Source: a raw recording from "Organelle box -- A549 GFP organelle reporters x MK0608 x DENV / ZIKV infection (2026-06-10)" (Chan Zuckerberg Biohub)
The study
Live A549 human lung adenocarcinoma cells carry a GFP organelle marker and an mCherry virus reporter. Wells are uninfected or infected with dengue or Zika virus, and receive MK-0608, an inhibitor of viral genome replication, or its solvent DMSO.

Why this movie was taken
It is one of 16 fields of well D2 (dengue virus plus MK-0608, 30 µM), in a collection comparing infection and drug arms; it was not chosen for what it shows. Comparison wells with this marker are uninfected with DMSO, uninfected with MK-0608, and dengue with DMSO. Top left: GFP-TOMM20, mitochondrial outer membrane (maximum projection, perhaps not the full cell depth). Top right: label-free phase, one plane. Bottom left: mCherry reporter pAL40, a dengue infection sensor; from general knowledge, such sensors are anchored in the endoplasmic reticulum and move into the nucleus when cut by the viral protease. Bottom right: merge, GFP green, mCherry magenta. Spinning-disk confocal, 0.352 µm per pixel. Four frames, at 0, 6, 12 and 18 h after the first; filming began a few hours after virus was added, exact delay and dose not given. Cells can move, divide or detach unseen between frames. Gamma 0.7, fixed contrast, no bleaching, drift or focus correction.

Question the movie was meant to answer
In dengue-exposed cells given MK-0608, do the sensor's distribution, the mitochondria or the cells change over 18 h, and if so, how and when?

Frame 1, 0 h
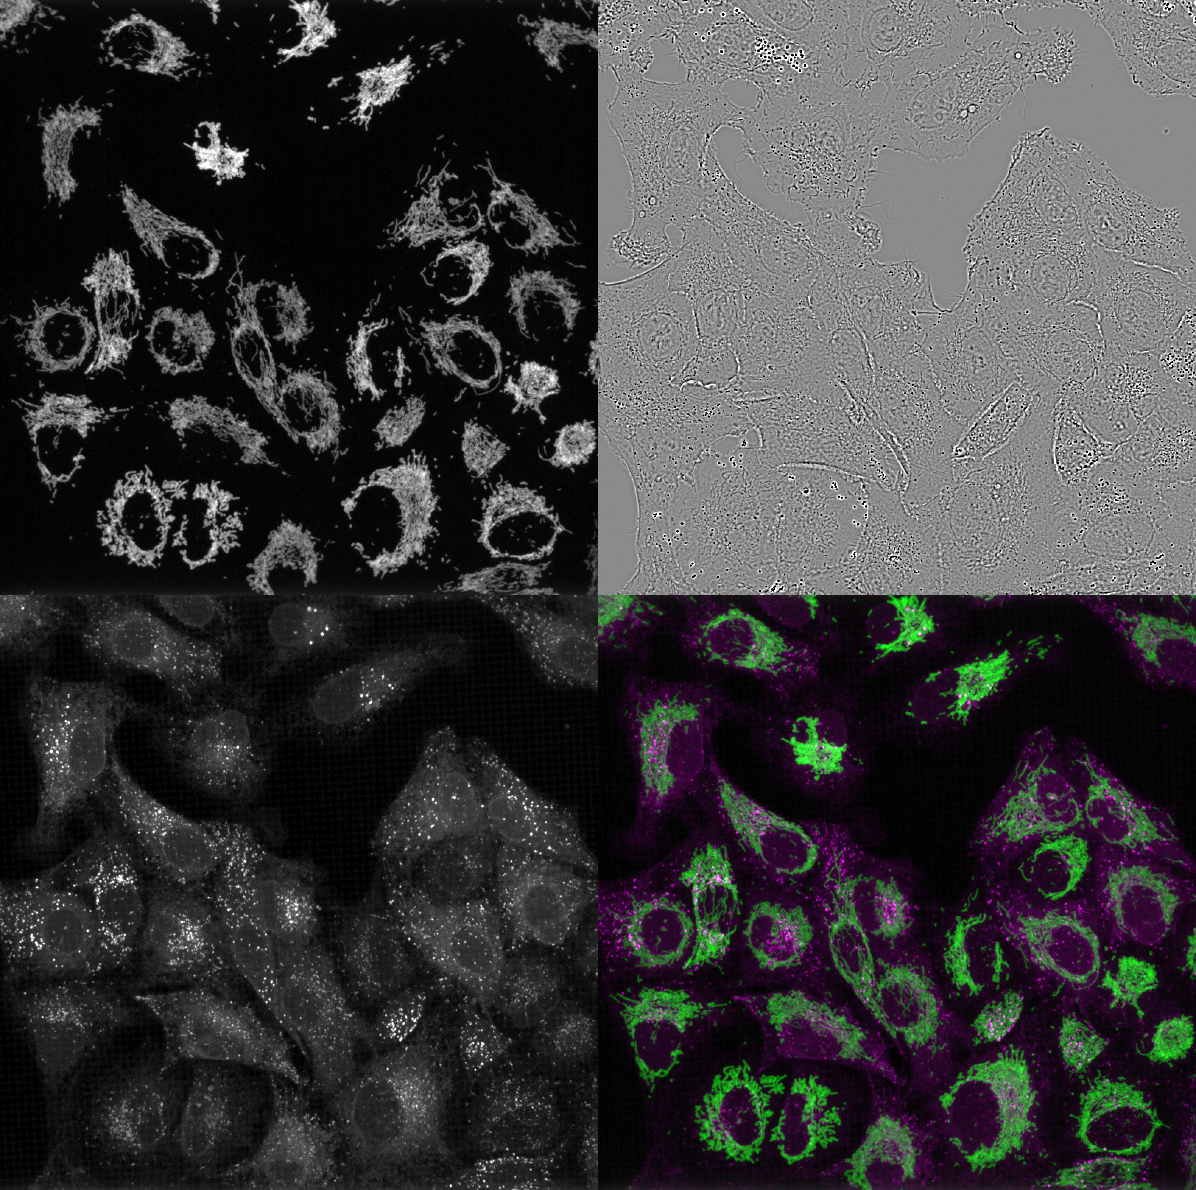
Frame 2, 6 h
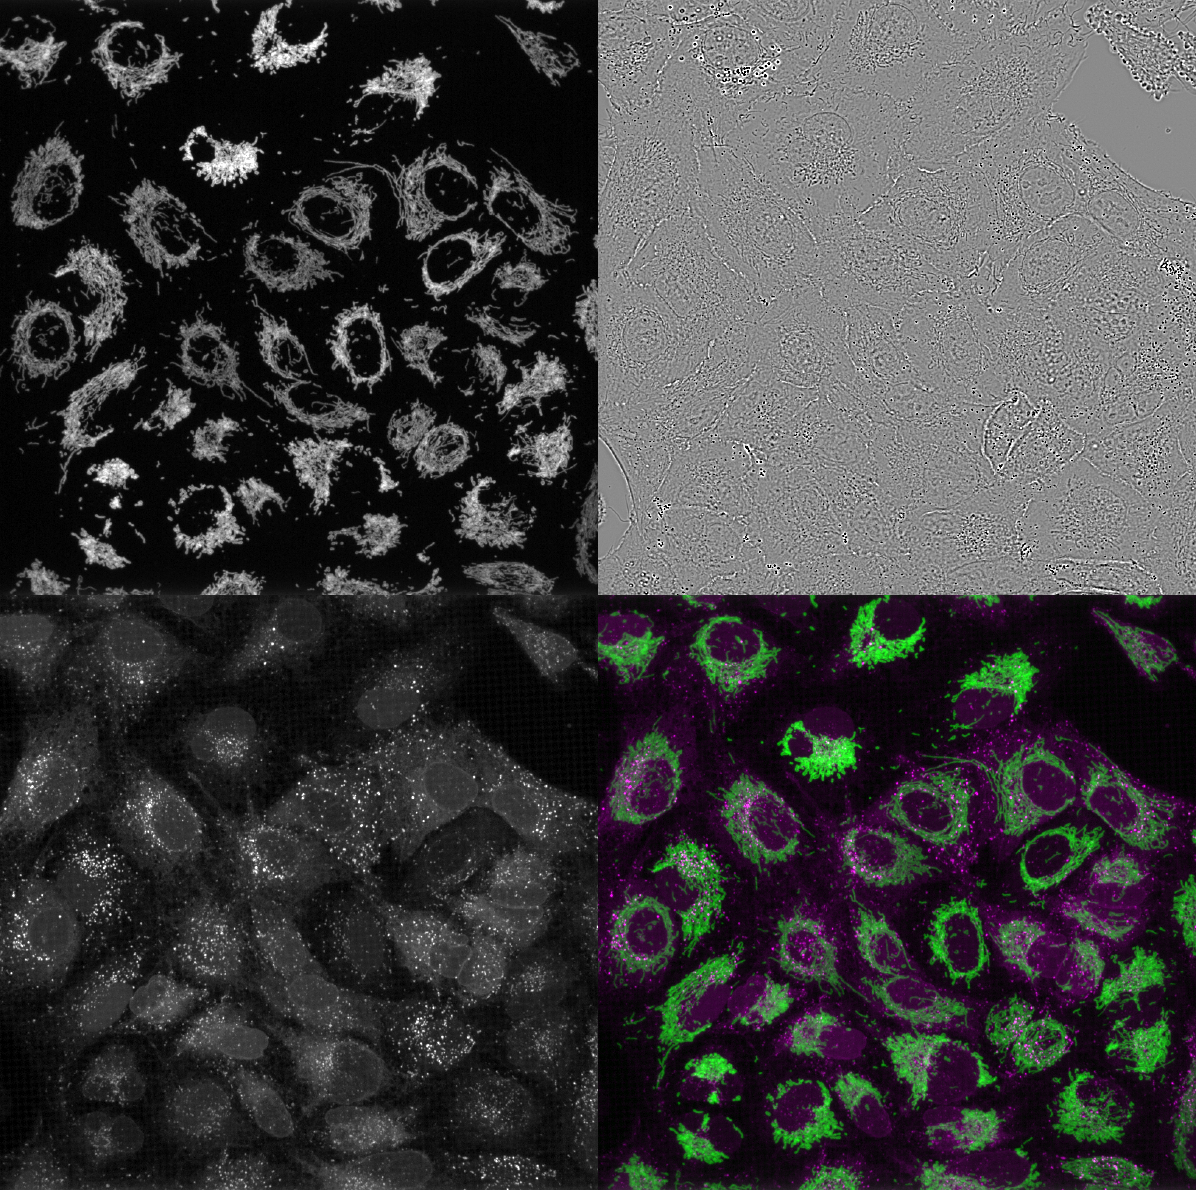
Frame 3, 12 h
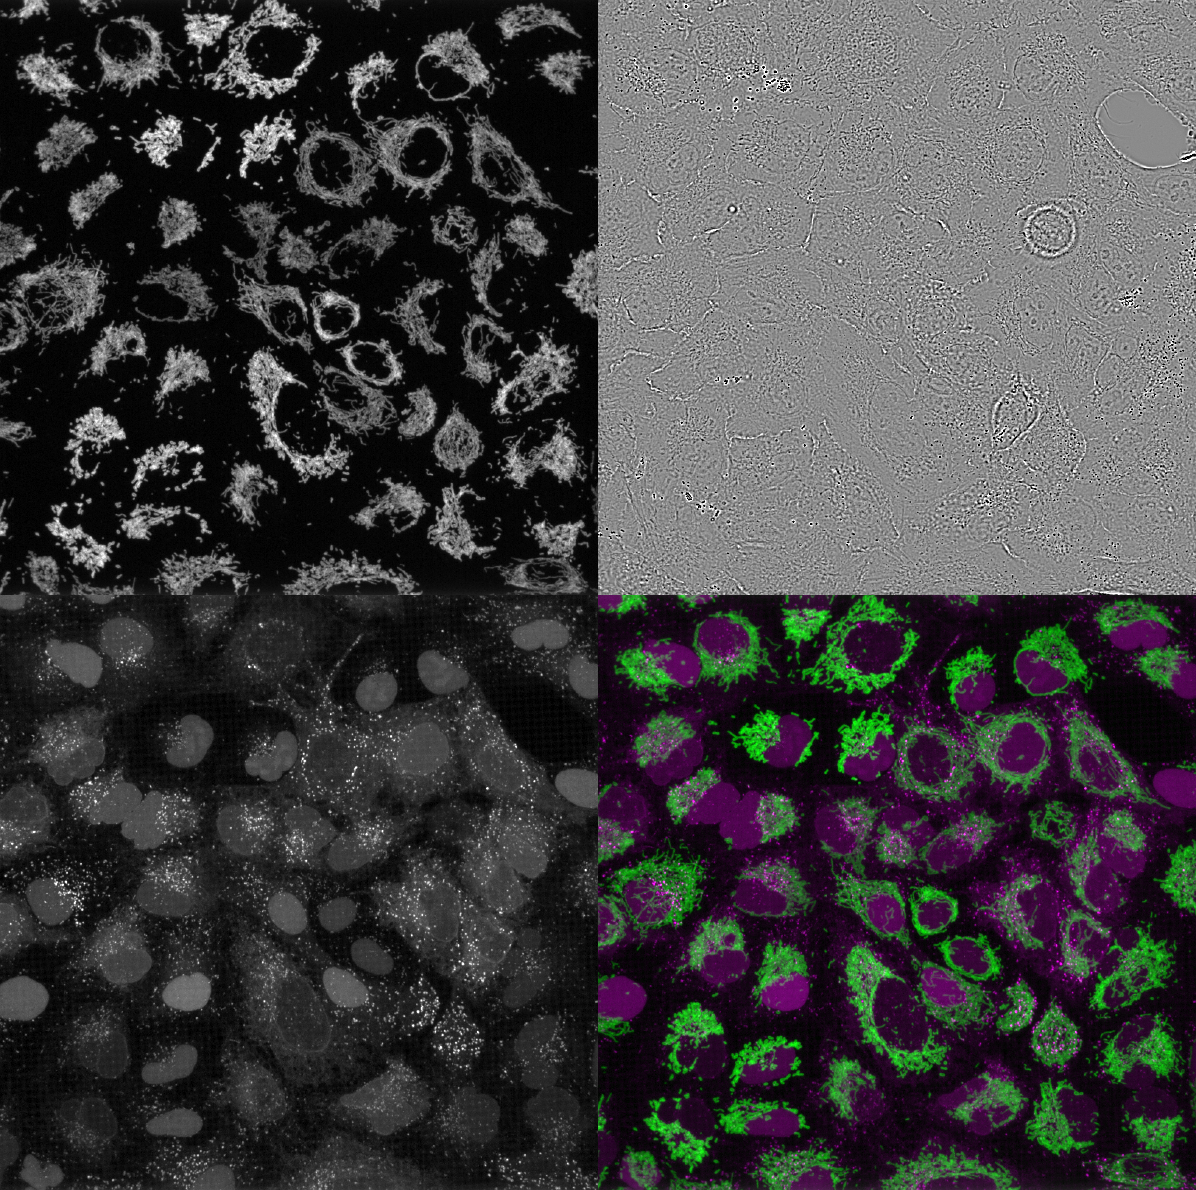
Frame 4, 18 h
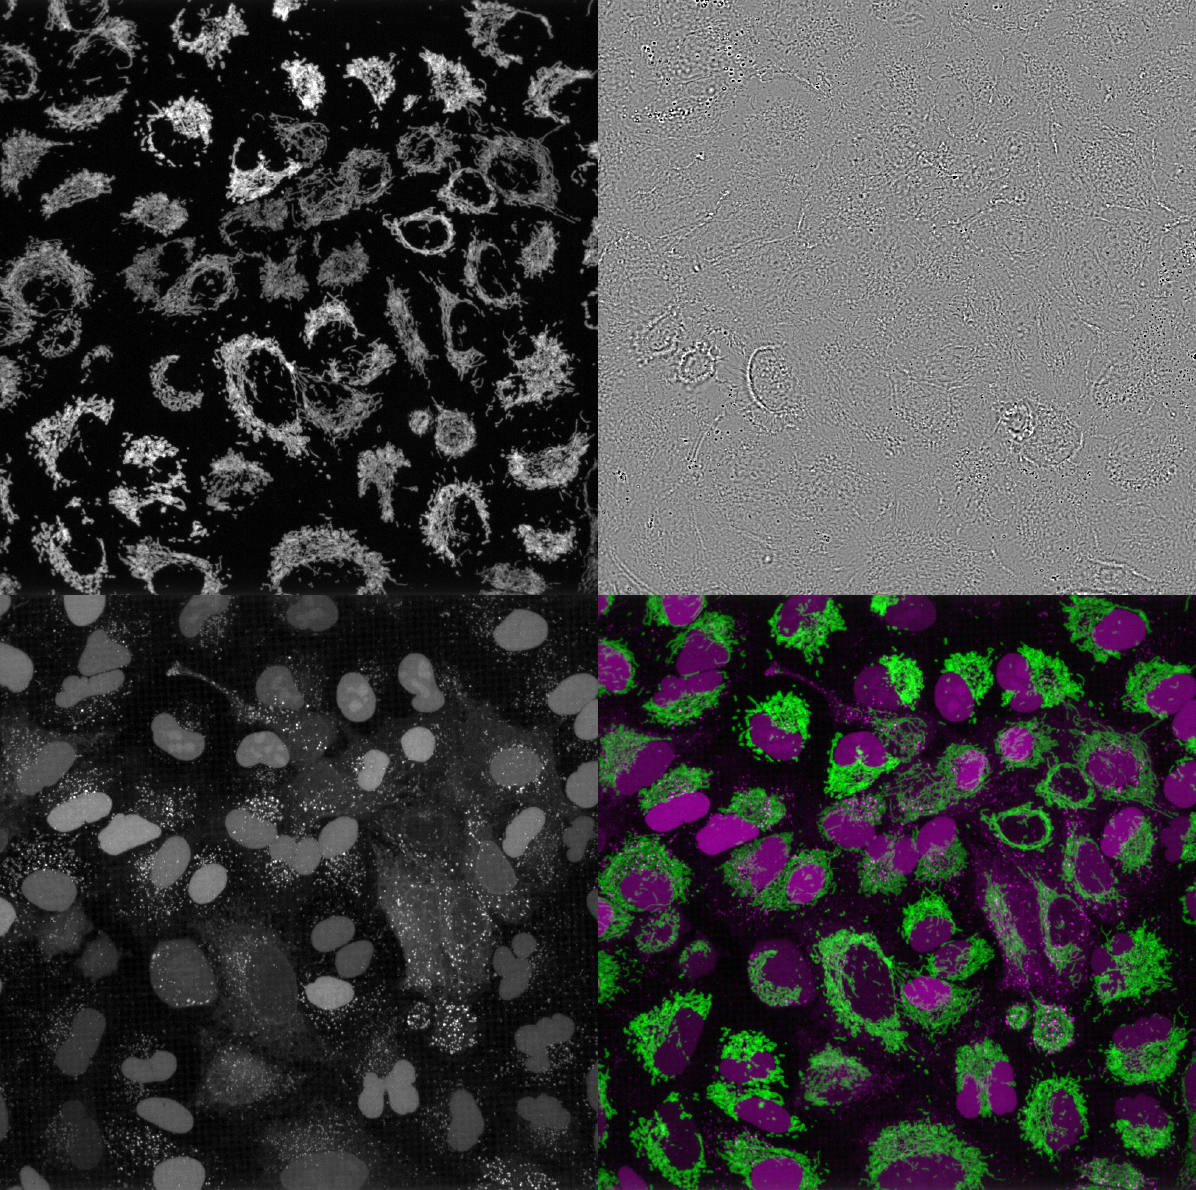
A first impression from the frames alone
Dengue sensor moves into most nuclei despite a replication inhibitor, late and unevenly. At 6 h few nuclei stand out. About 25 do at 12 h and about 45 at 18 h (counts from the notes), and cytoplasmic haze is low around the brightest. MK-0608 should spare entry and first translation, so protease made from incoming RNA might be enough to cut the sensor over time. Incomplete block of replication or a lower virus dose would give the same delay. If translation of incoming RNA is enough, the sensor reports entry and translation rather than replication, which would change how drug arms are read.

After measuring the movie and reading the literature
Drug delays, but does not stop, dengue sensor
In two filmed fields of one dengue-exposed well given a drug that blocks viral genome copying, an infection sensor still moved into about three quarters of the scored nuclei by 18 hours, roughly six hours later than in one well without the drug and in none of the 46 nuclei scored in uninfected wells.

What decides the mechanism was not measured: no viral RNA, NS3 or double-stranded RNA, no protease inhibitor, no replication-dead genome, and one well per arm. The cause below is inference.

The sensor is held in the cytoplasm until, by its generally understood design, the dengue protease frees it to enter the nucleus. In the main movie, exposed to dengue and given MK-0608, it is cytoplasmic at 0 h and later fills nuclei while the cytoplasm darkens. With corrected, picture-checked points, 0 of 18, 0 of 19, 19 of 40 and 37 of 47 nuclei exceed a nuclear/cytoplasmic ratio of 2 at 0, 6, 12 and 18 h; a second field of that well reaches 25 of 34. An automatic count agrees with the first reader's numbers: 2, 5, 23, 44.

Controls show that virus exposure is needed. None of 46 uninfected nuclei scored, with or without drug, passes the ratio. Dengue without drug moves the sensor earlier: 19 of 30 nuclei at 6 h in one field, and 24 and 26 bright objects in two fields. The drug well therefore lags by about one frame, roughly six hours. By 18 h its converted fraction (79% and 74%) approaches the untreated 85%, but its median ratio is lower (4.4 and 3.6 against 6.7).

The claim that the effect is strongest beside the former gap holds in one of four infected fields.

Why does it happen? I prefer slowed but leaky replication. Quoted potency of this compound against flaviviruses is 5-15 µM (PMC4862633), so 30 µM could leave some copying, and a sensor whose product accumulates would amplify it. In the one cell that could be tracked, nuclear gain grew in each interval. Two measurements go against me. Drug-treated nuclei are already slightly above uninfected ones at 6 h in both fields, which my first, misplaced points had hidden, and the later median rise is nearly linear. Both suit the first reader's idea that incoming genomes suffice, so it stays open at about one in six. A lower effective dose in that well would also give the lag.

Projection could blunt nuclear ratios but not create a rise confined to infected wells.

The nearest paper opened, PMC9640912, already shows such a sensor relocating from about 8 h; MK-0608 is known to inhibit dengue in A549 cells (PMC12928577). What is left as new is the delayed relocation under this drug, in limited searches. The practical lesson: a single late yes/no reading would understate the drug's effect; timing and level reveal it.

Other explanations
1. Protease from incoming genomes alone, copying fully blocked (about 17%, raised after the corrected measurement). For: the drug targets the polymerase and spares first translation; weak shift at 6 h; near-linear later median; cut sensor can accumulate. Against: gain grows over time in the single tracked cell; most nuclei reach full conversion only after 12 h. Not excluded.
2. Lower effective virus dose or later infection in well D2, with little drug effect (about 10%). For: one well per arm; would give the same lag. Against: wells look alike at 0 h, but that does not test dose.
3. Drug wearing off, added late, or spread to new cells: sub-cases of leaky replication, not separable here.
4. Drug effect, crowding or nuclear leakage without virus (about 2%). Against: 0 of 46 uninfected nuclei, with and without drug. General leakage would not concentrate sensor in nuclei.
5. Display or projection artefact (under 1%). GFP is a maximum projection; the mCherry projection is not stated. Overlap of cytoplasm over nuclei would blunt N/C, and fixed contrast, linearised ratios and uninfected wells argue against a display effect. Sparse 6 h frames limit timing to one interval.

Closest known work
Nearest: PMC9640912 (opened, passages): FlavER, an ER-anchored dengue-protease reporter in live U2OS cells. Same: relocation in infected cells only, from about 8 h, half-maximal about 14 h, linear rise in nuclear signal, cleavage tracking NS3 and virus dose. Differs: other cells; no replication-inhibitor arm in the passages read. Left as new: the delayed relocation under MK-0608.
PMC4862633 (opened, passages): same compound (7DMA) on Zika in Vero cells; µM potency; antigen almost blocked at 11 µM; addition can wait to about 10 h. Differs: virus, cells, no protease sensor.
PMC12928577 (opened, passages): MK-0608 active against DENV2 in A549 at 24 h; the S1 Fig caption suggests the dose curve is there, not seen. Differs: fixed antigen endpoint.
PMC7229856 (opened, passages): translation of introduced Zika genomic RNA read by luciferase within hours. Differs: no drug or protease sensor.
PMC5697845 (abstract only): NS3-activated dengue reporter.

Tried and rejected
A check hand-placed ratios and tracks: withdrawn, points misplaced by about 16 px; its 6 h 'no difference from uninfected' result (p=0.11) was wrong and reverses on correction. Two of its tracks were also wrong cells. 2x contrast counting: uninfected haze passes. Automatic spots as true per-cell fractions: many are not nuclei. Gap-edge effect: fails in 3 of 4 infected fields. Acceleration of threshold counts as proof of replication: rejected, thresholds can create it. A large computed shift at main frame 3 was treated as a failed correlation because the field is visibly in register. Searches for a dengue sensor under a polymerase inhibitor found none among the hits; no searches remain.

